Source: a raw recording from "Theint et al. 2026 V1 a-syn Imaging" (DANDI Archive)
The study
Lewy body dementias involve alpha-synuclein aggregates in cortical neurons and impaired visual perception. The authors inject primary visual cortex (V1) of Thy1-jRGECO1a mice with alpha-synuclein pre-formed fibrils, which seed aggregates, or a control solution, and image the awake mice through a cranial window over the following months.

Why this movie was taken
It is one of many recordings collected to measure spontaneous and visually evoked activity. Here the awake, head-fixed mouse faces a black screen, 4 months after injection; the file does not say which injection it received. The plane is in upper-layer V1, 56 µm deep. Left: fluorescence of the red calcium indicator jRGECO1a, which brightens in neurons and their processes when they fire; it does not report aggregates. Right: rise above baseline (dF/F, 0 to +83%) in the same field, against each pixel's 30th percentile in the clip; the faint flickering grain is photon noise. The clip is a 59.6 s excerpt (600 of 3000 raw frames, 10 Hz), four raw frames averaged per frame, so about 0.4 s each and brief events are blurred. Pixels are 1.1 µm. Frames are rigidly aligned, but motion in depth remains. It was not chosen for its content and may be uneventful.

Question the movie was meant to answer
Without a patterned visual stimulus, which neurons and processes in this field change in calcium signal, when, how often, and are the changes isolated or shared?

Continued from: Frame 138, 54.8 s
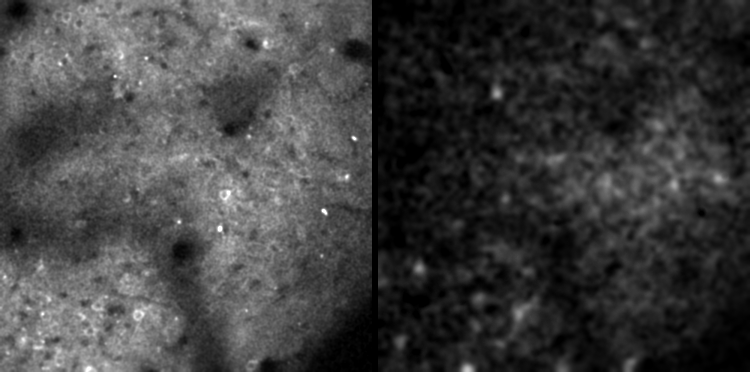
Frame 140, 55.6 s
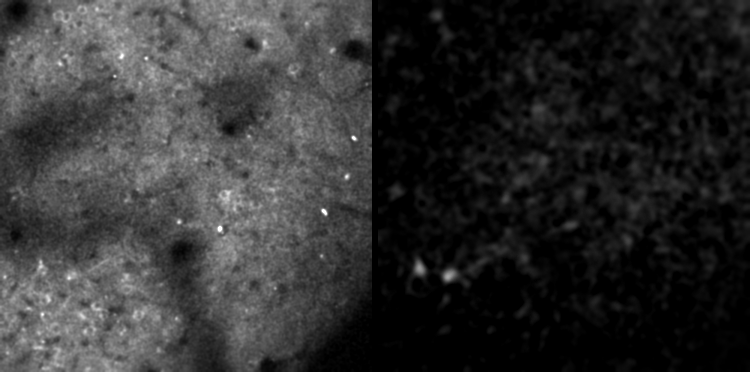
Scattered layer 2 neurons stop firing first, then the shared neuropil signal collapses. By 55.2 s the lower-edge soma, the right-side spot and the soma at the upper-left shadow's edge lose much of their rise, while the haze spreads more evenly and is, if anything, slightly stronger. Their earlier drop fits separate bursts ending and calcium being cleared, and suggests that other dendrites and axons carry the shared signal.

By 55.6 s the haze has fallen from about 13% to 3%, most completely in the lower part of the field. The upper-left rings and other inactive landmarks keep their shapes, so this is probably a real loss of shared input. The prominent corner ring fades with it but stays faintly outlined, as a cell ending its burst would.

The triangular body is already raised at 54.8 s, strengthens by 55.2 s and stays bright at 55.6 s against the falling neuropil, so renewed firing is likely. A compact neighbour lights only at 55.6 s, a further private event.

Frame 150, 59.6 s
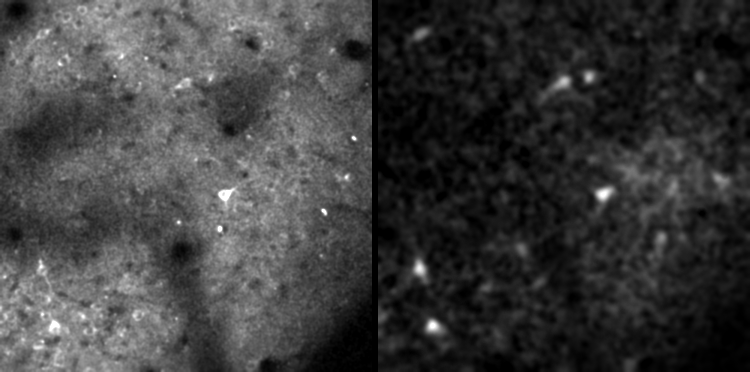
Scattered layer 2 neurons fire together, fall quiet, then re-engage in different combinations. The triangular body and two corner cells are raised at 56.4 s. By 56.8 s several upper-left somata surge with them, and a thin process, probably a dendrite, brightens beside the central ring. By 57.6 s nearly all signal has gone, yet the rings remain visible in place and the same cells keep faint residues, so shared spiking followed by calcium clearance explains the collapse.

From 58.4 s another corner pair lights briefly, while one earlier corner cell recovers and stays bright to 59.6 s, suggesting a second burst. A soma between the upper vessel shadow and the upper-right vessel peaks at 58.8 s as neuropil calcium rises to its lower left, through dendrites and axons, to about 18% by 59.6 s. At 59.6 s the central ring, last strongly active at 2.8 s, flares with a short process, and an elongated upper body brightens further from its start at 59.2 s; neighbouring outlines hold, so firing is the likely cause. The clip closes with activity both private and shared.

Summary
Superficial V1 generates spontaneous activity at two scales: private spike bursts in scattered layer 2 neurons, and shared rises in the surrounding dendrites and axons. Spikes admit calcium, which jRGECO1a reports; signal falls as calcium is cleared.

Until about 10 s, cells fired briefly and mostly out of step, with co-active groups at 2.8 and 4.4 s. Larger shared rises peaked at 13.6, 20.0, 23.6, 41.6, 50.8 and 55.2 s, at 11 to 16% above baseline, with somata joining and leaving at different times. From 26 to 36 s neuropil was mostly quiet, with its minimum at 29.2 s, while cells in the crowded layer 2 corner kept firing. An elongated upper soma, distinct from the upper-edge soma of the first seconds, then stayed active from 36.4 to 43.6 s, outlasting two neuropil collapses. Cell groups flared at 48.8, 54.0 and 56.8 s; after the last, signal vanished by 57.6 s with rings still in place.

The imaged plane was steady. Abrupt field-wide drops, as at 10.4, 16.4, 22.0 and 55.6 s, left inactive rings, vessels and bright puncta unchanged, so they are mainly falling calcium; at most slight movement is possible near 38.8 s.

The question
Largely answered for this minute. Scattered layer 2 somata, a few probable dendrites and the neuropil all change without patterned input, and changes are both isolated and shared. Of 66 spots that stood out clearly from their surroundings, 46 were active at least twice; a typical event lasted 1.2 s (middle half 0.8 to 2.0 s), though 0.4 s averaging merges spikes and shortens nothing below that. The triangular body brightened at least ten times. Private bursts are clearest against quiet neuropil: the upper-edge soma at 7.6 and 22.0 s, the triangular body at 29.6 s, a corner ring at 32.8 to 35.2 s. Shared firing is best supported at 23.6, 54.0 and 56.8 s. The number of active cells follows neuropil only moderately (r = 0.56). Fibril effects cannot be judged.

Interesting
1. Neuropil and somata separate. Near 51 s and 54.4 s neuropil rose while somata faded, and at 54.8 s it reached 21% right of the central ring but 5% upper left. In V1, neuropil fluctuations are known to be more coherent over distance than those of cell pairs (PMC5519560). Here they could reflect long-range axons or apical tufts fed from elsewhere. Moderate confidence in the separation, low in the source. Test by imaging labelled axons and tufts separately, with the animal's movement and pupil recorded.

2. The triangular body and its thin process brightened together at 32.8, 51.2 and 54.0 s. Back-propagating spikes could fill the dendrite. Fairly confident that the cell fires, since its surroundings do not change; low in mechanism. Test with fast imaging of soma and dendrite plus targeted electrical recording.

3. Several compact bright spots persist from 0 to 59.6 s without appreciable dF/F, and their brightness does not follow the neuropil. jRGECO1a is known to accumulate, unresponsive, in lysosomes in V1 (PMC4846379) and in Thy1-jRGECO1a lines (PMC6181368), which could explain them; lipofuscin is the alternative. Fairly confident they are not spiking. Test with emission spectra, lysosomal staining, and unlabelled littermates.

